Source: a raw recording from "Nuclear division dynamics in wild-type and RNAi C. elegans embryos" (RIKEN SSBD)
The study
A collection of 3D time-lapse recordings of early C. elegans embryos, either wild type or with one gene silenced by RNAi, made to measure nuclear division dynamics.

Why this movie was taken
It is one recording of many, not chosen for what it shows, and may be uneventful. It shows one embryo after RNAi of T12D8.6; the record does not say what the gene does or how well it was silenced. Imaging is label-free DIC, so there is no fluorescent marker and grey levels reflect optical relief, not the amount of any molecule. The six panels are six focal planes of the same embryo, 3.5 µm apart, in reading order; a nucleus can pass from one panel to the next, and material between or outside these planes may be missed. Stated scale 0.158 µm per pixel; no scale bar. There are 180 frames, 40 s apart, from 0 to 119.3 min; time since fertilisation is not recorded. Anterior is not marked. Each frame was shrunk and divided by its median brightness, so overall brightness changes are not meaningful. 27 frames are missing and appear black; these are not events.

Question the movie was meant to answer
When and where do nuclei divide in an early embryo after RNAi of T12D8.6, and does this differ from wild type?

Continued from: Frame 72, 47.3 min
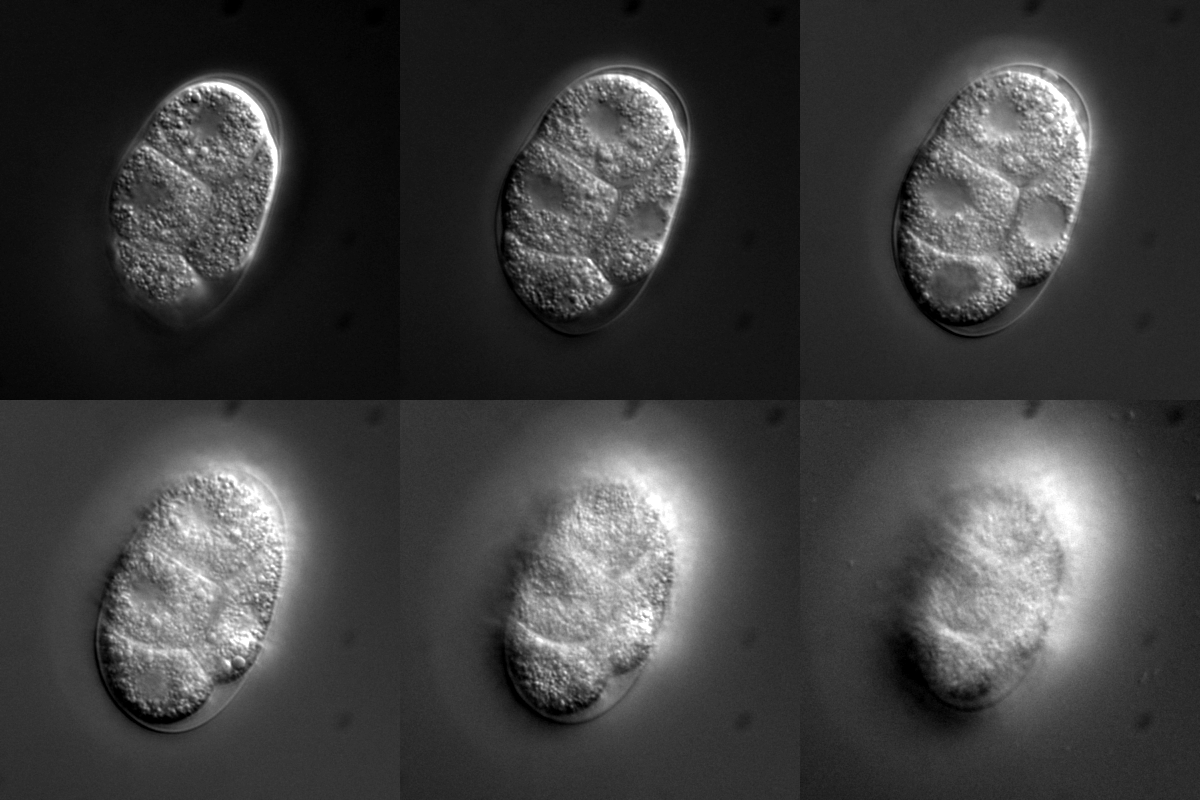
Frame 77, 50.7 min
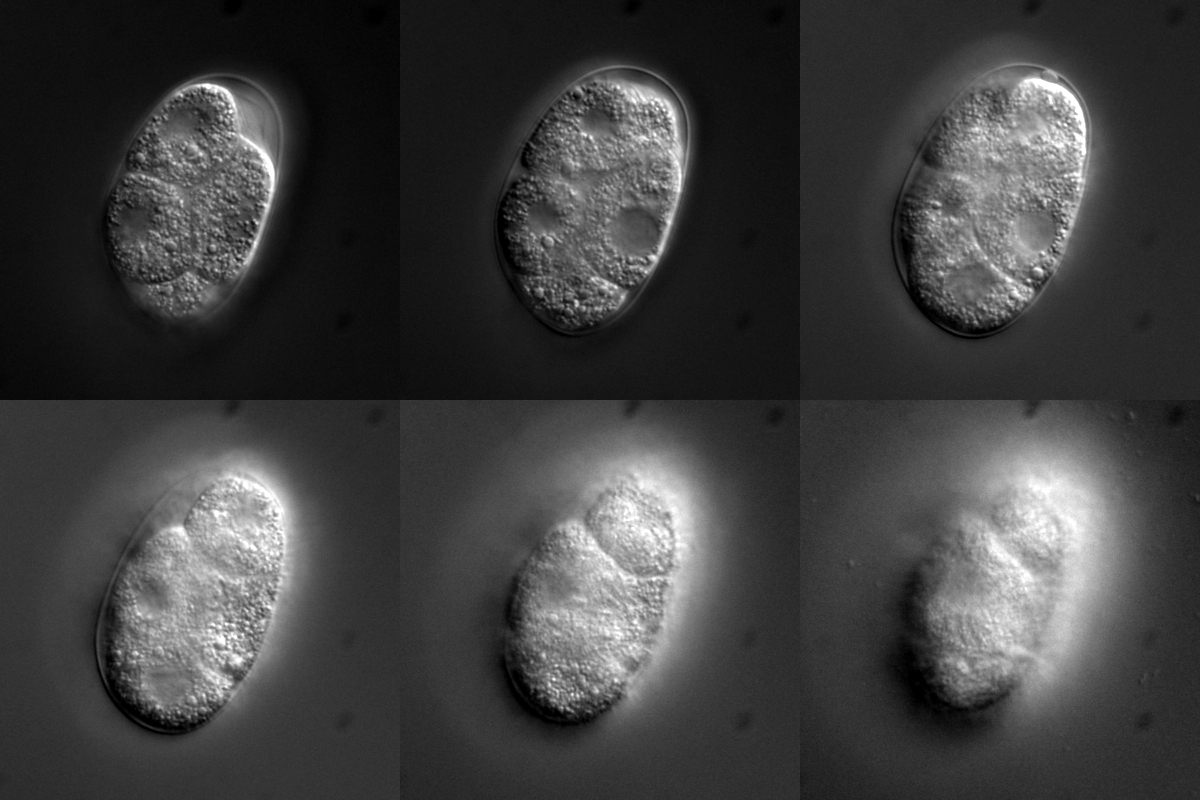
ABa and ABp have gone through mitosis together and are in cytokinesis, supporting the earlier hint that they were nearing division first. Their clearings spread toward the shallow and deep planes by 48.7–49.3 min. From 50.0 min, furrows and rounded lobes separate shallow from deep portions. Both spindles therefore probably lay largely through the depth of the embryo, across the left–right axis. Envelope breakdown and anaphase are not cleanly resolved, nor is closure of the furrows.

The deep AB portions sit farther anterior than the shallow ones, with deep ABa bulging separately at the anterior-ventral end. In wild type, chiral actomyosin flow helps skew these spindles, placing left daughters anteriorly. If the planes run toward the embryo's left, the handedness matches.

EMS and P2 still hold round, intact nuclei, so AB leads as in wild type. The EMS–P2 notch closes as EMS and P2 pack together, probably under pressure from the reshaping AB cells.

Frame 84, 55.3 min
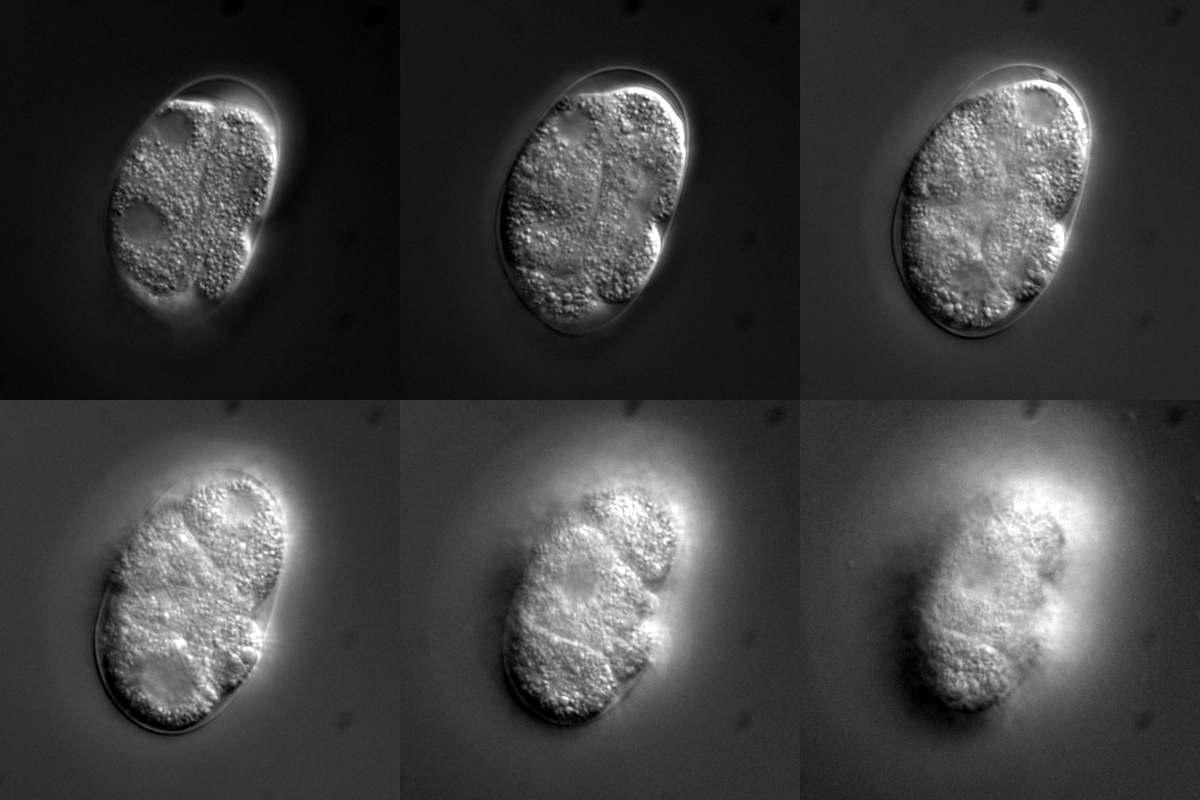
EMS has entered mitosis and begun cytokinesis, following the AB daughters. Its nucleus is sharp and round at 51.3 min, still a broad rounded clearing but less crisply bounded at 52.7 min, and replaced by 54.0 min by a clear zone elongated along the embryo's long axis. Envelope breakdown therefore fell close to 53 min, and the elongated zone is probably the spindle. A ventral notch appears at 54.7 min and deepens by 55.3 min, separating presumptive anterior MS from a posterior lobe, E, that pushes along P2. Closure is not yet clear.

In wild type, P2's Wnt/MOM-2 and MES-1/SRC-1 signals align EMS's spindle anteroposteriorly and distinguish E from MS. The orientation here fits that pathway, but fate is not visible. EMS furrows about 4–5 min after AB, keeping the expected order.

Four rounded AB nuclei are now recognisable, two shallow and two deeper, supporting completed nuclear segregation in both AB divisions and envelope re-formation. P2 retains its nucleus, so the germline precursor remains last, as in wild type.

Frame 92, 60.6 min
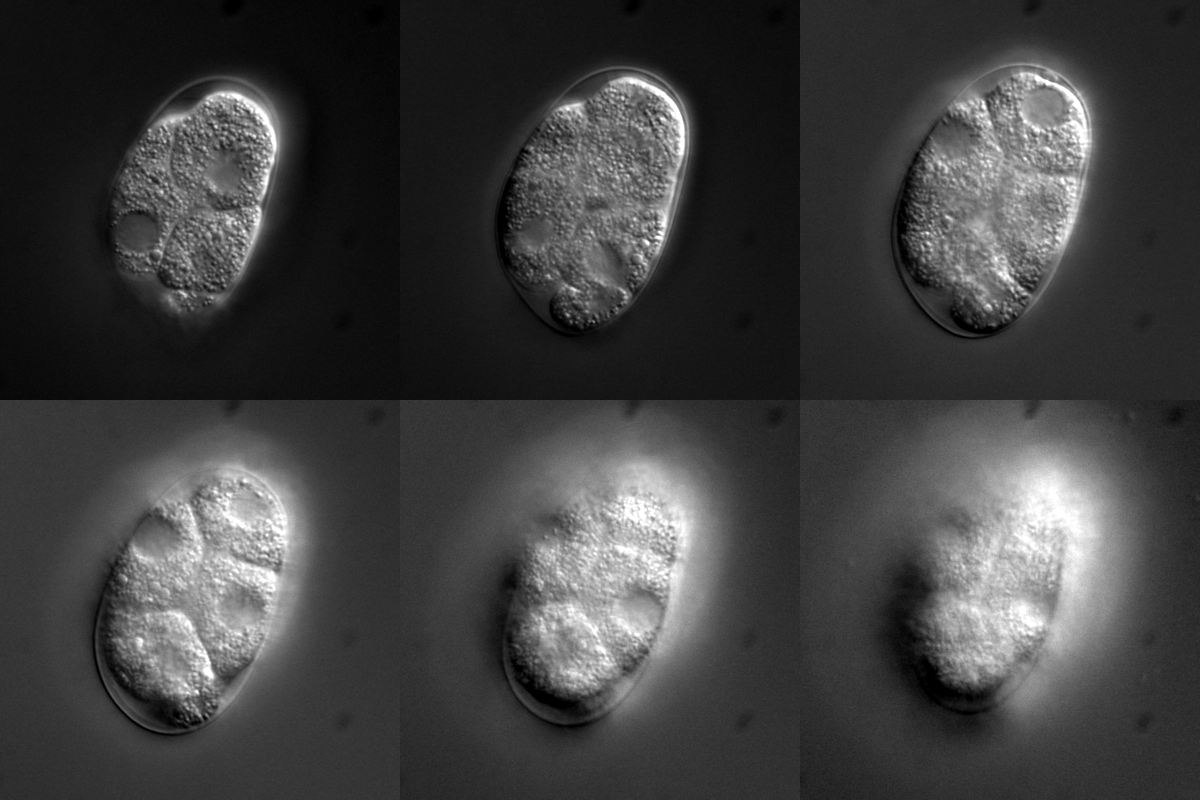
P2, the germline precursor, is dividing last, after EMS finishes. EMS's furrow separates MS from E, each with a rounded nucleus by 57.3 min. This confirms that chromosomes segregated and indicates envelope re-formation. P2 still has a round nucleus then; an oblique, elongated clear zone at 58.7 min suggests mitotic entry, although envelope breakdown is not resolved. By 60.6 min a small posterior lobe bulges toward the shallower planes beside E, while P2's larger part lies deeper. This is probably cytokinesis producing P3 and C, with closure unclear. In wild type, P2 reverses its polarity and places P3 next to E; the lobe's position fits, but its fate is not visible.

The whole cell group also rolls about its long axis, mainly after 57.3 min. The shallow ABa daughter sinks, the deep ABp daughter moves ventrally and shallower, and MS swings toward the upper surface's centre. This coordinated motion suggests rotation under packing forces rather than independent crawling. The AB nuclei remain intact, and the division order still looks wild type.

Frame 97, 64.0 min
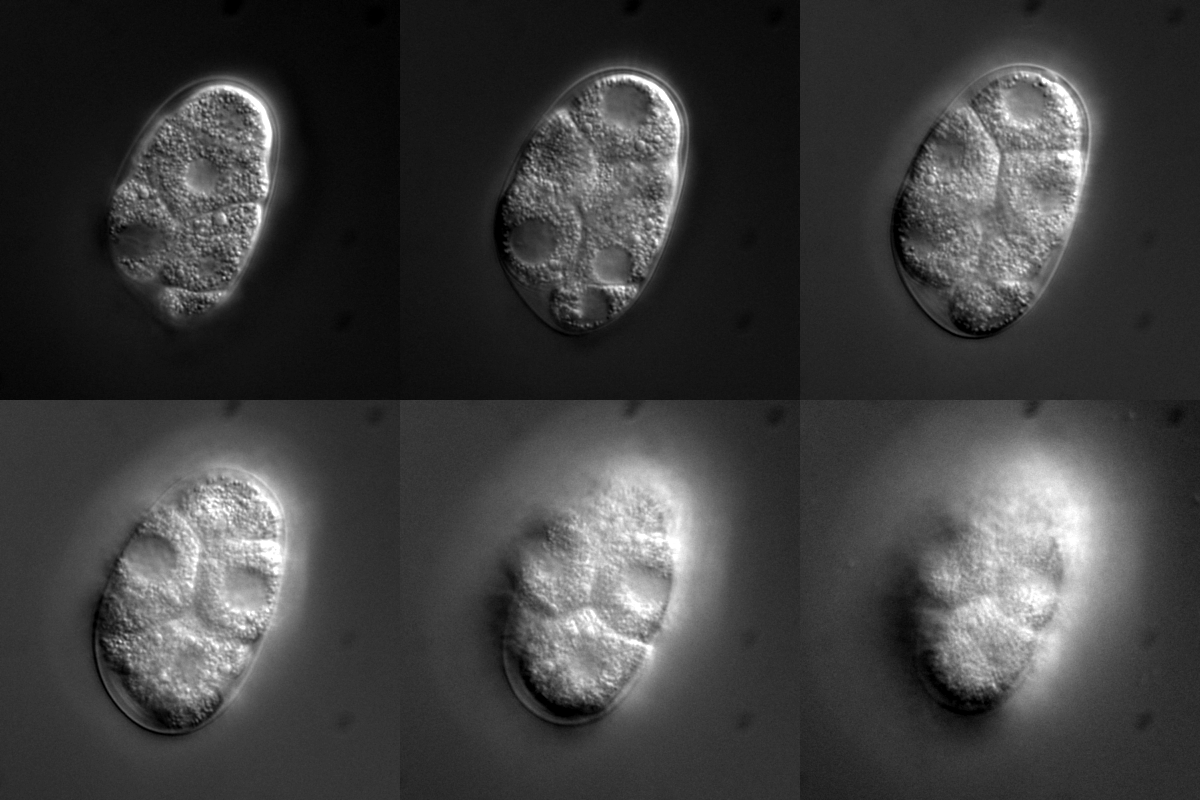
P2 has finished dividing, so the embryo has probably reached the eight-cell stage and all cells are in interphase or preparing for mitosis. The small lobe next to E, presumptive P3, is closed off by a sharp boundary and gains a compact clearing by 63.3–64.0 min. Presumptive C has only a hazy clearing in the deeper planes. Both are probably re-forming nuclei, and P3's small size fits the unequal germline division seen in wild type.

C also loses its rounded, domed outline between 62.0 and 63.3 min and meets its neighbours along straighter boundaries, while the anterior-dorsal notch under the shell fills in. As after earlier divisions, falling cortical tension probably lets adhesion spread the contacts.

The roll continues: the dorsal ABp daughter's nucleus sinks while the anterior ABa daughter's rises and MS shifts dorsally across the upper surface. The four AB nuclei are large and still bounded. They should enter mitosis next, but no envelope breakdown is visible, and nothing departs clearly from wild type.

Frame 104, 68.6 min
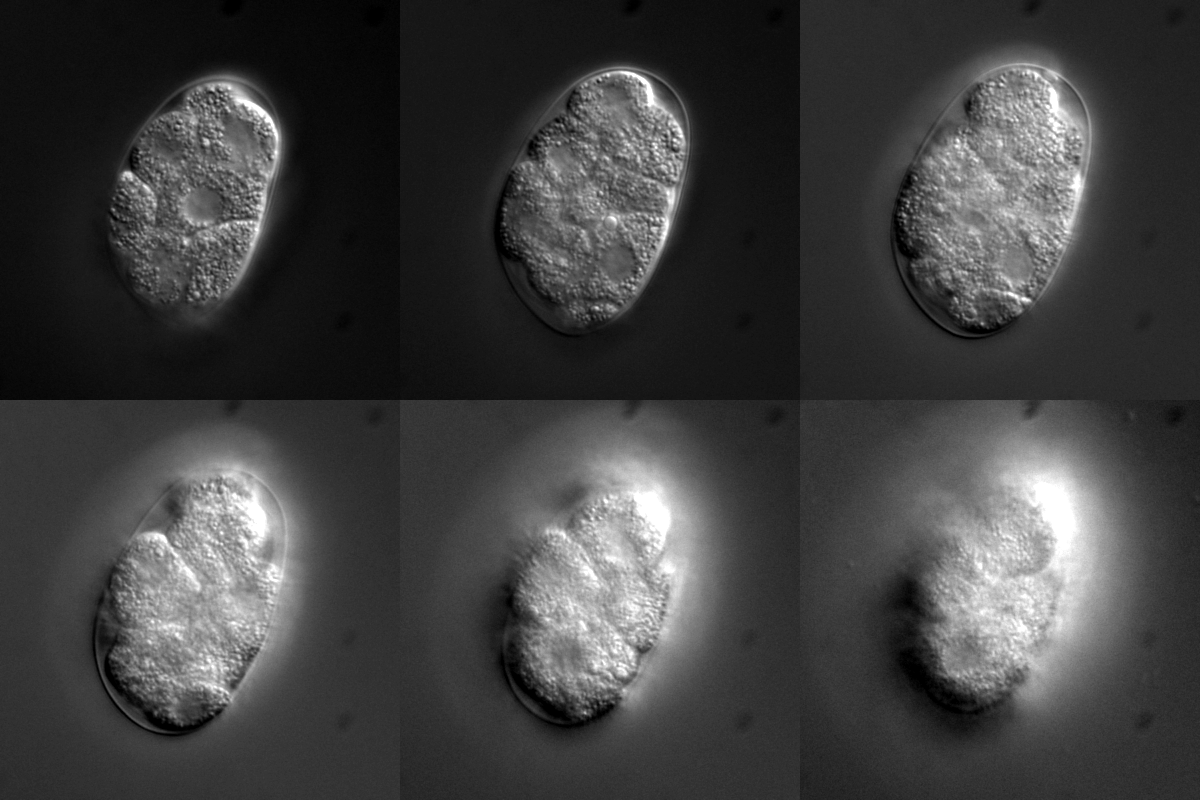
The four AB granddaughters have gone into mitosis almost together, and at least some have probably begun cytokinesis, as the embryo moves from eight toward twelve cells. Their nuclei are still bounded at 65.3 min. The two deeper ones blur by 66.6 min and are gone by 67.3 min, when the anterior and dorsal nuclei look fainter. By 68.6 min none of the four is clear, so envelope breakdown was probably near-synchronous rather than simultaneous. Cells then round into lobes with deep notches, opening space beneath the anterior shell, as expected when mitotic cortical tension overcomes flattened contacts. Spindles, and therefore division axes, are not resolved.

AB-derived cells also extend into the shallowest plane, and MS's nucleus shifts posteriorly, probably displaced by them. MS and E keep round nuclei, C's is now recognisable at depth, and P3 shows a rounded clearing by 67.3 min. AB therefore still leads. The tempo is slow, however: about 35 min separate AB's division from this round, against 28–31 min in four wild-type embryos of the same collection. A slightly cooler stage could cause this as readily as the RNAi.

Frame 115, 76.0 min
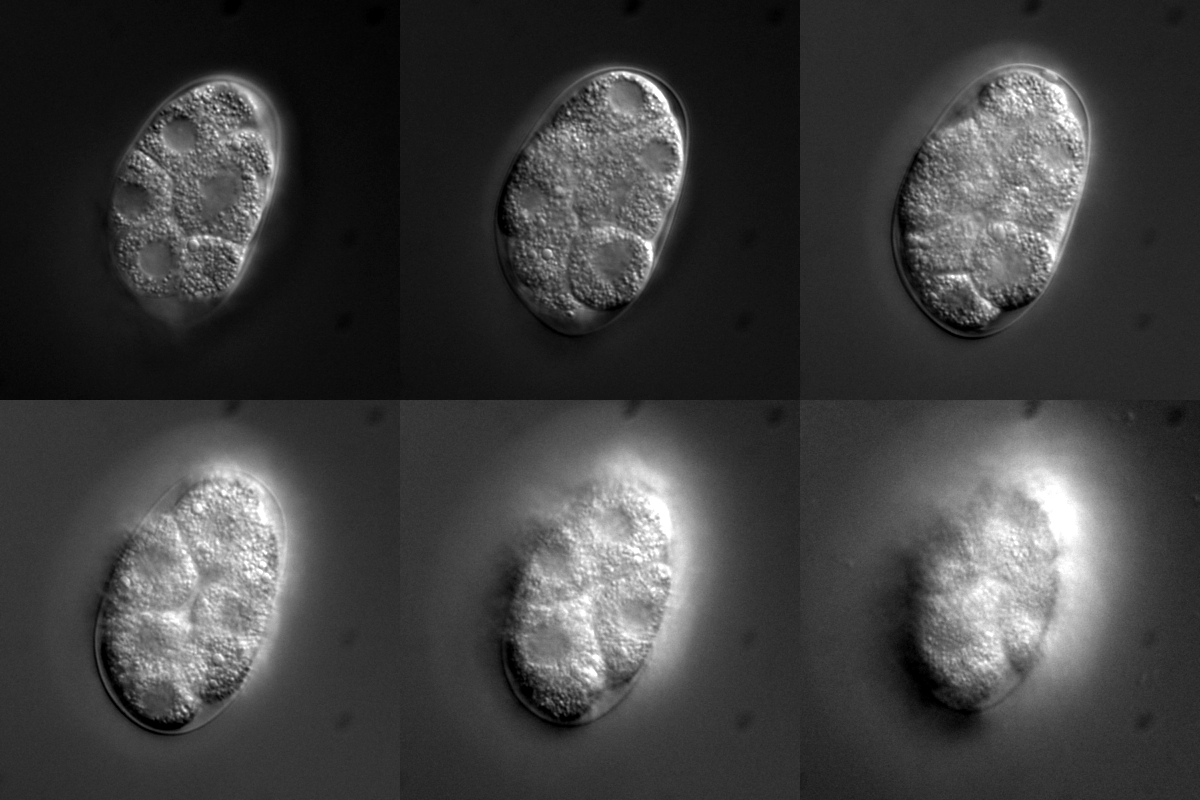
The AB lineage has completed its third round of division, bringing the embryo to about twelve cells, and MS and E are now probably entering mitosis. AB-derived cells show re-forming nuclei from about 70.0 min. By 71.3 min several are round and bounded in both shallow and deeper planes, so segregation has succeeded in at least those lineages, although I cannot count all eight daughters. Their lobes flatten together, and the space beneath the anterior shell largely fills by 73.3–74.6 min, probably as mitotic cortical tension falls and contacts spread again.

MS keeps a sharp nucleus until about 73.3 min; by 76.0 min its clearing is larger, irregular and hazy, so its envelope has probably broken down. E rounds into a domed cell against its neighbours by 74.6–76.0 min, and its clearing softens, as expected when cortical tension rises near mitosis. Neither shows a furrow. Presumptive C and P3 retain recognisable nuclei, so MS and E follow AB and precede C and P3, as in wild type.

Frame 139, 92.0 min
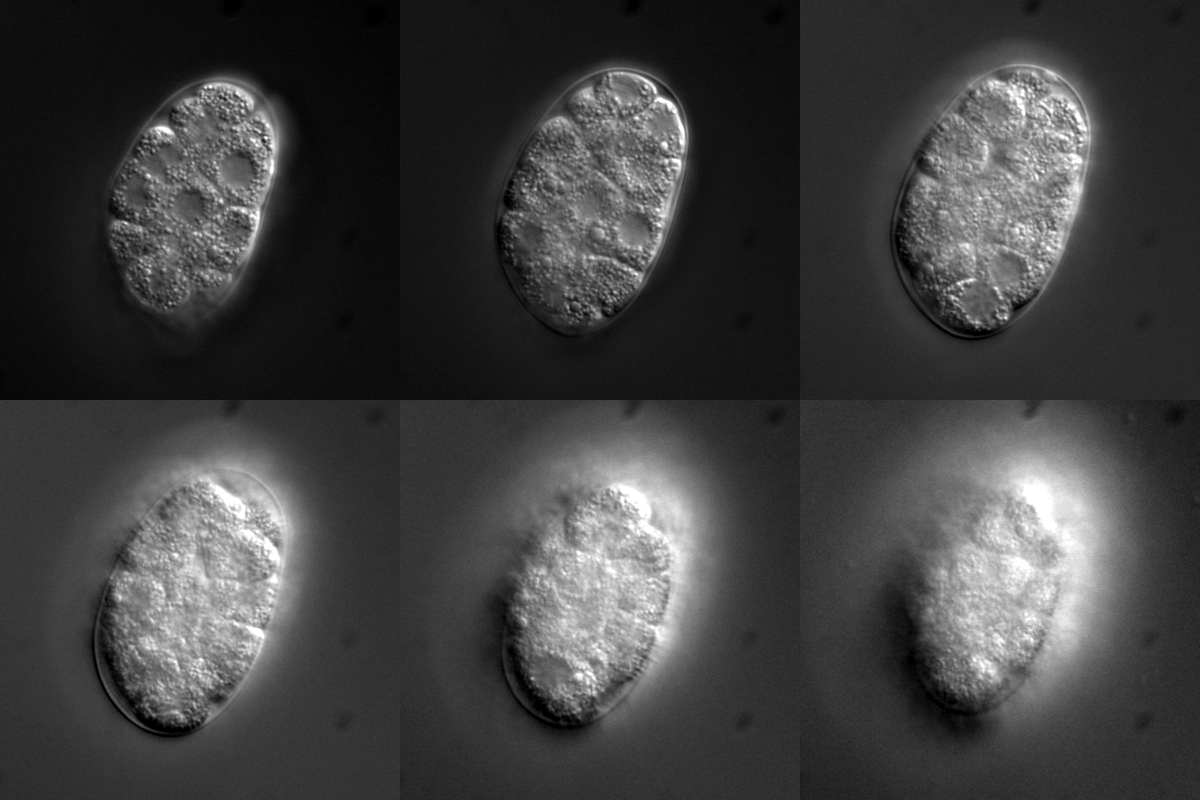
The embryo has moved from about twelve cells toward the mid-twenties: the endomesoderm divides first, C probably follows, then AB begins its fourth round. MS carries an elongated, oblique clear zone at 76.7 min, shows two separated clearings and a ventral notch at 77.3 min, and has become two cells by 78.7 min, each with a nucleus soon after. E is still a single domed cell with a broad hazy clearing at 77.3 min; a boundary and separate nuclei replace it by about 80–82 min. MS therefore divides slightly ahead of E.

The deep nucleus of presumptive C fades by about 82–83 min, and new boundaries partition its territory at 84.7–86.7 min, so C probably divided then. P3, followed at the posterior tip since its birth, keeps an undivided nucleus and so remains last.

The anterior, presumably AB, nuclei grow large through 84.0–86.6 min. Between 89.3 and 92.0 min, many cells round into smaller lobes separated by notches, as expected when mitotic tension and cytokinesis reshape a packed tissue. The sharp nuclei left near the upper surface belong mainly to the MS and E daughters.

AB's interval has lengthened to about 22 min. Four wild-type embryos of the collection show the same lengthening but take 17–18 min here, so tempo is slow while order is preserved. E's daughters still lie near the surface.

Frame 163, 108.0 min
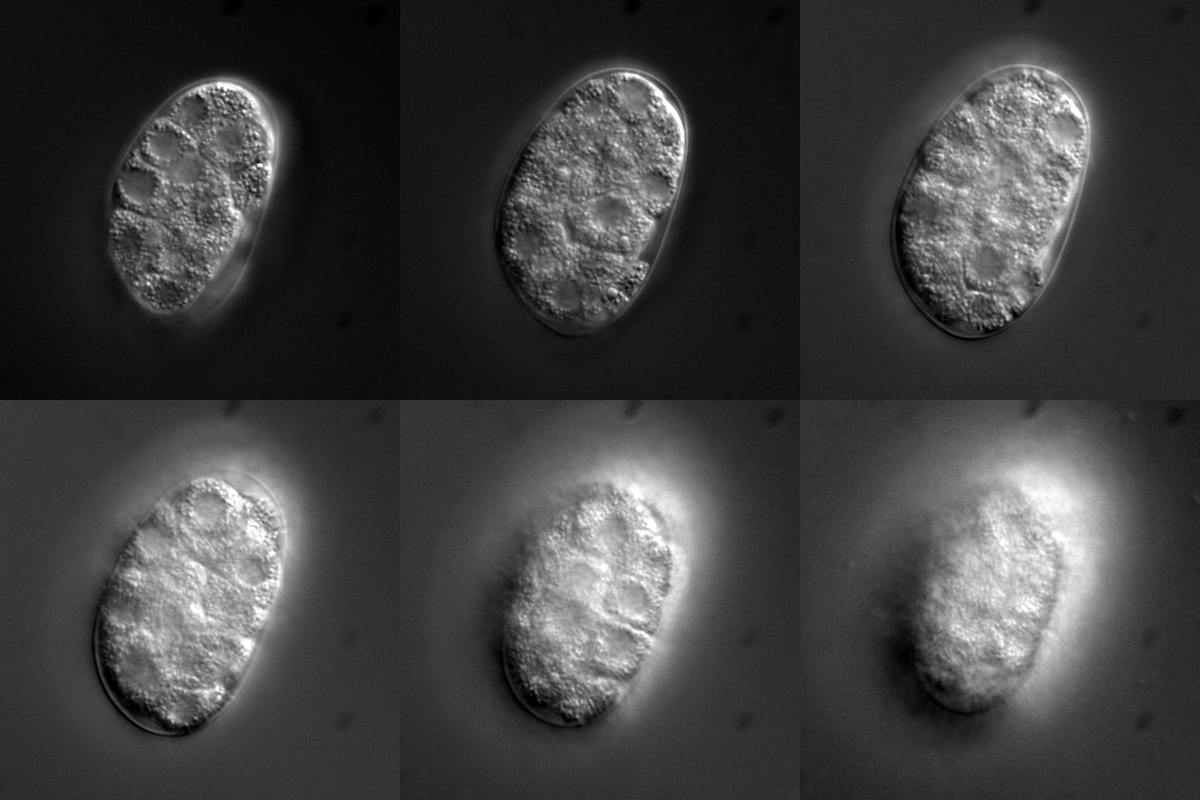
The embryo finishes the fourth AB round, then divides later-cycling lineages and probably begins gastrulation. Small rounded nuclei fill the anterior by 94.6–97.3 min, indicating mitotic exit in several AB descendants.

P3, at the posterior tip, follows. Its clear zone elongates at 94.6 min and separate lobes and clearings replace it by 97.3 min, so it probably divided. The roughly 34 min since its birth fits a slow germline cycle.

The two MS daughters near the upper surface keep sharp nuclei until about 100 min. By 102.6 min, clear zones elongated along the embryo's long axis replace them, consistent with spindles, and notched lobes follow at 105.3 min. That is about 25 min after MS divided, whereas the presumptive E daughters keep intact nuclei throughout. In wild type, high WEE-1.1 extends the Ea and Ep cycle [PMC4152275].

The more anterior of these E daughters also moves inward. Its nucleus lies about 6 µm beneath the ventral shell at 98.6 min and nearly 10 µm beneath it at 108.0 min, while a gap opens at the ventral-posterior surface outside it. Ea and Ep are the first cells to internalise in wild type, at about the 26-cell stage [PMC3583717], so this is probably early ingression, driven there by apical actomyosin contraction. Order remains wild-type-like.

